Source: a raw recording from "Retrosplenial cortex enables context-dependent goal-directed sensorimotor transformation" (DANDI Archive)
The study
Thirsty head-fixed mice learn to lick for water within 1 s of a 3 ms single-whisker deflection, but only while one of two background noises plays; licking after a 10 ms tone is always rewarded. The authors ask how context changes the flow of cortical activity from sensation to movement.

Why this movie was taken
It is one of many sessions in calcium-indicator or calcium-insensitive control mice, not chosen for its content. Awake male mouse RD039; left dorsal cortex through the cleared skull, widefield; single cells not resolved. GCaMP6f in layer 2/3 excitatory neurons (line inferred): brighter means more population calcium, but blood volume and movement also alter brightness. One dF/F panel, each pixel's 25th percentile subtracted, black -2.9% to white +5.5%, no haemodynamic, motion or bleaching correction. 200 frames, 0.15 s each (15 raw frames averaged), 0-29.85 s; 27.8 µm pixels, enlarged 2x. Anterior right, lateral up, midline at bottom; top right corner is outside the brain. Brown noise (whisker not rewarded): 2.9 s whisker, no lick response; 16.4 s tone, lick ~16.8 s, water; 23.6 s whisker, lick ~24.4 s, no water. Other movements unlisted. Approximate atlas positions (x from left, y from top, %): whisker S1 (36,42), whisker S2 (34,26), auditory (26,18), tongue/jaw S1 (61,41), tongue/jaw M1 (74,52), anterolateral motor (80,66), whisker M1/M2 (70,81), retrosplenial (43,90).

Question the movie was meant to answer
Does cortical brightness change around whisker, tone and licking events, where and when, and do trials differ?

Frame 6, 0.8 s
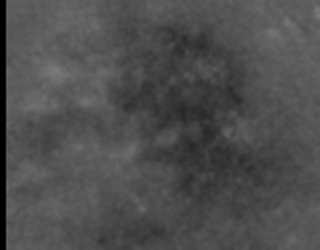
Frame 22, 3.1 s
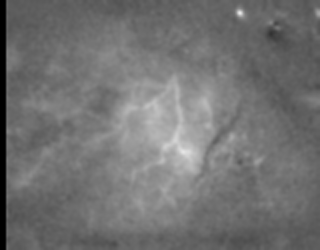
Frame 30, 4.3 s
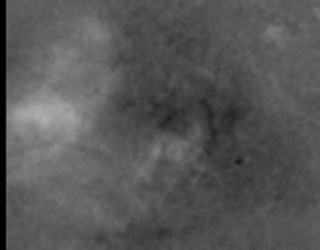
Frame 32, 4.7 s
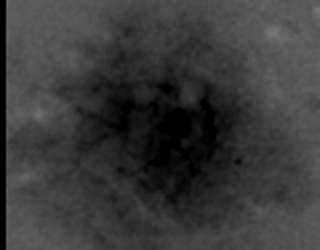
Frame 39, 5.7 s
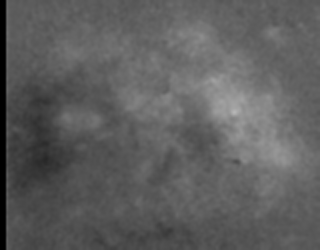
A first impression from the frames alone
The post-bout low starts lateral to the limb calcium peak, nearer the arterial trunk, after four limb bouts. Seen: after each large limb bout the early darkening is centred lateral to the bout itself: around tongue/jaw S1 at 0.8 s, at the lateral edge of the limb patch at 4.3 s, blackest around the face S1 trunk at 18.8-18.9 s, and around the trunk again at 25.5-25.6 s. The brightest limb calcium lay clearly more medial (0.0, 3.3, 17.0, 24.6 s). Notes 4 and 5 treat the low as an aftermath in the tissue that was active; the early phase does not fit that fully. Established: dilation can propagate upstream along pial arteries. Inference: blood volume rises first near the feeding trunk, so widefield dF/F loses signal over a neighbouring area. Alternatives are lingering limb calcium masking an equal absorption there, or orofacial activity recruiting its own blood flow.

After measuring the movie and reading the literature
Darkening starts beside the active limb patch
In one mouse's half-minute clip, all four bursts of presumed limb-area activity were followed by a blood-like darkening that appeared first on the face side of the bright patch, but in other clips this happened in only 9 of 15 bursts and its cause was not tested.

The tests that would settle the cause could not be run: there is no haemoglobin reflectance or isosbestic channel, no face video, and no raw data free of the percentile baseline. One test that could be run, whether the lateral trunk changes first, came out against the first reader's mechanism in 3 of 3 measured bouts.

What is seen is clear in this clip. After 4 of 4 bursts in presumed limb cortex, the image darkens first on the lateral, face side of the bright patch, by about 22, 30, 60 and 50 display pixels (images). In 3 of 4 the low then moves to within about 13 pixels of the calcium focus in 0.3-0.6 s.

Beyond this clip the claim weakens. In four other GCaMP movies, 9 of 15 bouts begin at least 20 pixels lateral of the peak. Roughly half the analysis area lies that far lateral, and early dark pixels are bound to avoid the brightest tissue, so this is not clearly more than geometry gives. Some bouts run the other way.

The low is probably blood absorption. It outlines branching vessels, and one mouse with calcium-insensitive GFP shows similar lows. A fall in neuronal calcium is not required.

Why lateral first remains open. Vessel contrast falls within one or two 0.15 s frames from trunk to twigs; published upstream dilation reaches the trunk last. Half-fall of tissue brightness is nearly simultaneous from y 60 to 180, while the fixed-threshold crossing is up to 0.45 s later medially. Lingering calcium would do this, but so could the baseline choice. My regression test of masking failed its control: GFP, with no calcium, showed equal or stronger dependence on peak height in 2 of 3 events. Position mattered beyond peak height in 4 of 4 main bouts, yet reversed in one bout of the same mouse's other session. GFP lows drift medially in 3 of 4 events, so part of the drift is vascular. The two lick bouts have the largest offsets, which leaves face-driven blood flow possible.

My best account is therefore a shared vascular low plus fading limb calcium, at about even odds, with proportions unknown.

The source paper's text does not report this, and its dF/F Methods describe no haemodynamic correction. The nearest paper opened, PMC12119086, already shows movement-related, spatially uneven haemodynamic occlusion of GFP, including widefield. What remains is a local example of that known confound: a face-area dip after limb activity should not be read as neuronal suppression without correction.

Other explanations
1. Blood volume truly rises first near the lateral feeding trunk (the first reader's inference), about 15%. For: darkest tissue surrounds the trunk in bouts 3 and 4; position effect 4 of 4. Against: vessel contrast leads at the trunk in 0 of 3 bouts and has no consistent order in 3 of 3 GFP events (differences at most 0.15 s); upstream propagation predicts twigs first, trunk last. One or two frames is too coarse to exclude fast spread.
2. Orofacial activity recruiting its own blood flow, about 20%. For: the two lick bouts, 3 and 4, have the largest offsets. Against: bout 2 has no lick response and still shows 30 px. The test needed, jaw and face video, cannot be run here.
3. Selection effect, about 10%: the darkest pixels early in a fall are necessarily away from the brightest tissue, and more of the mask lies lateral than medial. For: 9 of 15 elsewhere. Against: 4 of 4 in the main movie and coherent vessel-shaped maps, but 4 of 4 is a small number.
4. Neuronal suppression beside the limb patch, about 3%: vessel shapes and GFP argue against it.
5. Motion, percentile baseline or clipping as the whole cause, about 2%: motion relief is visible at 18.75 s, but early offsets in bouts 1, 2 and 4 precede clipping.

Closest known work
PMC12119086 (opened at passages) is nearest: GFP fluorescence in mouse cortex changes with locomotion, inversely to vessel cross-section, unevenly across areas, also in widefield. Same confound; the passages read do not map an offset from a calcium peak. What is left as new is only that description, in 4 of 4 bouts of one clip.
PMC5003860 (opened at passages): haemoglobin absorption contaminates widefield GCaMP; dilated vessels darken. Same mechanism, no such offset seen in passages read.
PMC7481125 (opened at passages): whisker-evoked retrograde pial dilation in awake mice, 1.15 mm/s (OCT angiography) and about 1.6 mm/s (intrinsic imaging). Predicts trunk last.
PMC6286957 (opened at passages): forepaw-evoked pial dilation in anaesthetised rats; gap junctions contribute; cites distal-to-proximal spread.
PMC8270975 (opened at passages): vessel onsets overlap between compartments in mouse S1, compatible with no resolved order here.
PMC4922613 and PMC11931294: opening text in search results only.

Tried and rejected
Single-pixel extremes were disturbed by the outside-brain corner and a midline bright spot, so masked 5% centroids were used. The earliest weak dark spots at the anterior edge were not scored. Peak-height regression was meant to test masking, but GFP gave equal or larger coefficients in 2 of 3 events, so it was rejected as evidence for calcium. Vessel timing was not read as propagation, since differences equal one or two frames. The GFP and other5 events at 24 s gave no coherent lateral-to-medial course; both are reported as negatives. Pixel correlations carry no significance, because pixels are not independent. Literature searches for a limb-to-face haemodynamic offset found none; that is not proof of absence.

